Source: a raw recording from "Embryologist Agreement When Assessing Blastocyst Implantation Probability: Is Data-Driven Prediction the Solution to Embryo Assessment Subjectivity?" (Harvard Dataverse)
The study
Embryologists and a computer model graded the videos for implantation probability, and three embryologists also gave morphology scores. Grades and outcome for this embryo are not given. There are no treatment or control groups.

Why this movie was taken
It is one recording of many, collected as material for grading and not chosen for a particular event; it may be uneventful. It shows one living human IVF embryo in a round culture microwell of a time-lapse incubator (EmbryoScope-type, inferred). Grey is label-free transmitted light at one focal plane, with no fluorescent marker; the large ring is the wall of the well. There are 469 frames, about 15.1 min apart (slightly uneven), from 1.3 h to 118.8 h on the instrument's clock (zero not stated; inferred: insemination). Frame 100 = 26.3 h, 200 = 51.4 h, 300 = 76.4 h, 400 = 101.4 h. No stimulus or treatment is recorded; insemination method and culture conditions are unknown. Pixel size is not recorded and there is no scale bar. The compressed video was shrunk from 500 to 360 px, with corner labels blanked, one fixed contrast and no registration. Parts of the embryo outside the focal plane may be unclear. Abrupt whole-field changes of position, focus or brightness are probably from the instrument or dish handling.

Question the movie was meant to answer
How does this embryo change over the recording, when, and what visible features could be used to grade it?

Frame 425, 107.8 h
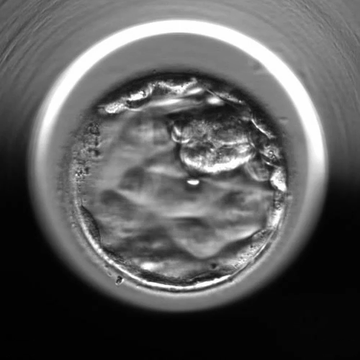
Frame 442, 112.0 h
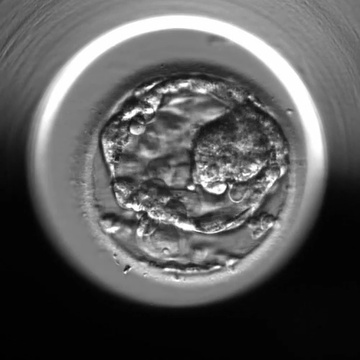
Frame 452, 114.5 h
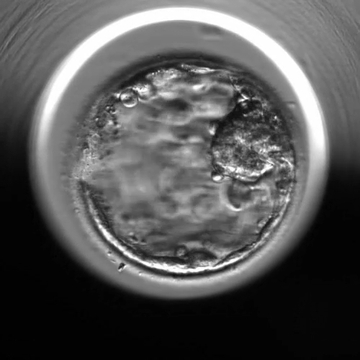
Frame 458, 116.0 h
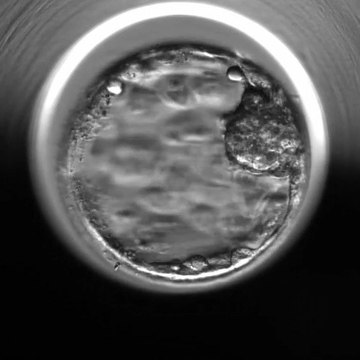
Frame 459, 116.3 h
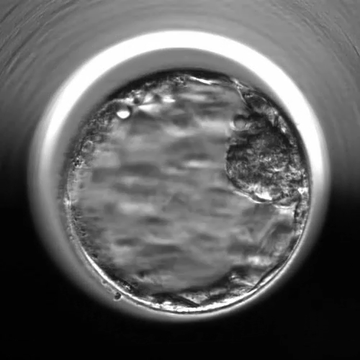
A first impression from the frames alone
Refilling after collapse is faster than the original expansion. From the widths in the notes, the embryo gained about 15% in 2 h after the collapse (112.5–114.5 h), against about 13% in 3.8 h and 10% in 3.5 h before it. The frames agree: strongly collapsed at 112.0 h and fully stretched at 114.5 h. Inference: the limit before collapse was probably the zona's resistance or leakage rather than pump capacity. The zona may have been softened by earlier stretching, or the folded trophectoderm may simply re-spread elastically at first.

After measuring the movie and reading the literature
Collapsed human blastocyst regrew twice as fast
In one human embryo that suddenly collapsed, the outline then widened about twice as fast as it had when first passing through the same sizes; why is not known, and four other refills, mostly after smaller or earlier collapses, showed little or no such speed-up.

A human blastocyst grows by pumping fluid into its cavity and stretching its shell, the zona pellucida. Here growth was steady: the radius rose about 0.9-1.0 px per 15-min frame over f384-437, apart from one small dip and a short plateau before it. Between frames 440 and 441 the embryo collapsed and much of its wall left the zona. Hand outlines give a radius of 82 px against about 117.5, roughly 65% volume loss if spherical.

The speed-up is real in this embryo. From f446 the radius grew 2.0 px per frame. Crossing 95-100 and 100-105 px took about half the first-pass time (2.0x and 2.35x); a second edge measure gives 2.4x. Larger-size bins are unreliable because fits jump. Well width is unchanged, so magnification is not the cause; frames were not averaged or resampled. With one focal plane, a hidden change in height is not excluded, so volumes are inferred.

It is 1 of 5 refills. Two shallow dips, one here and one in TCYP_1462, refilled about 1.1x as fast as before (1.5x if the plateau before the first is counted). Two collapses with the zona unstretched or hardly stretched, in VSYF_113 and XEIC_820, gave about 1.3x with poor fits. No second deep collapse of a stretched embryo was available, so depth dependence is only a suggestion.

The cause is untested. The zona recoiled only part way, to about 94.5 px by f445 (eye-matched circles), against about 73-76 px when first filled (weak fits). It should therefore resist less on the second pass, and average filling over f441-446 (about 240,000 px3 per frame) exceeds that before collapse (111,000-157,000). But the first two steps after collapse, when resistance should be least, gave only about 113,000 and 180,000, before rising to about 303,000 (my arithmetic). And no slowing appeared near the old maximum; beyond f459 tracking fails. Lower back-pressure leads, at about 40%, with rising transport or resealing junctions and reserve wall surface close behind. The reader's brief elastic re-spread is disfavoured; pump capacity as the limit is neither shown nor excluded.

Quick recovery is ordinary: most collapsed human blastocysts re-expand within about 3 h (PMC11247853), and faster flux after fluid loss is shown in the zebrafish ear (PMC6773445). What I did not find in print is the size-matched comparison. The record does not mention it; the paper could not be opened.

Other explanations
1. Increased fluid transport or resealing of junctions after collapse (about 25%). For: filling ramps up over f441-446 instead of being fastest at once; a mouse result quoted in PMC6993169 says Na/K-ATPase demand rises after strong collapse. Against: no direct measurement here.
2. Reserve trophectoderm surface or stress-relaxed cells re-spreading easily (about 20%). For: thick folded wall at f441-444, and sizes already reached are retraced. Against: the purely initial elastic version is disfavoured, since the first steps were slow and the fast rate lasted to f458.
3. Re-uptake of leaked fluid or solute held under the zona (about 5%): untested.
4. Developmental acceleration (about 5%). Against: radial rate stayed near 0.9-1.0 px/frame over f384-437, then doubled within about 2 h.
5. Projection or tracking artefact (about 5%). Two edge measures, sharing a fitted centre, and the kymograph agree; unseen height change is not excluded.
Pre-collapse leakage cannot be separated from back-pressure.

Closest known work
PMC11247853 (nearest; passages opened): human blastocyst collapses found by AI; first collapse after full blastocyst recovers in 1.0 +/- 5.8 h, and most embryos re-expand within 3 h. Same: quick refilling after human collapse. Left as new: a size-matched comparison with first growth in the same embryo, and partial zona recoil, neither seen in the passages read.
PMC6773445 (passages opened): zebrafish otic vesicle; puncture raises fluid flux, which decays as size recovers, because pressure inhibits flux. Same principle; different organ, induced, no zona; here no decay was seen.
PMC6993169 (passages opened): human collapse (>50% volume) and outcome; cites mouse Na/K-ATPase work.
PMC10546075 (passages opened): review of spontaneous collapse; mechanism unclear.
PMC6334947 (passages opened): thawed human blastocysts; expansion rate correlates with trophectoderm cell number.
None of these three gave a before/after rate comparison in the passages read. PMC8933899 and PMC11595650: titles/openings only.

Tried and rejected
Testing whether the rate falls beyond the previous maximum (f459-469): rejected, fits switch between lines after the focus step. Automatic edge fits at f441-444: rejected because they sit between zona and embryo; hand outlines used for f441-443. Automatic fits in other2 and early other4: poor. Magnification change: rejected. An earlier reading that zona-free filling was uniformly fast: withdrawn, because its first two steps were not.

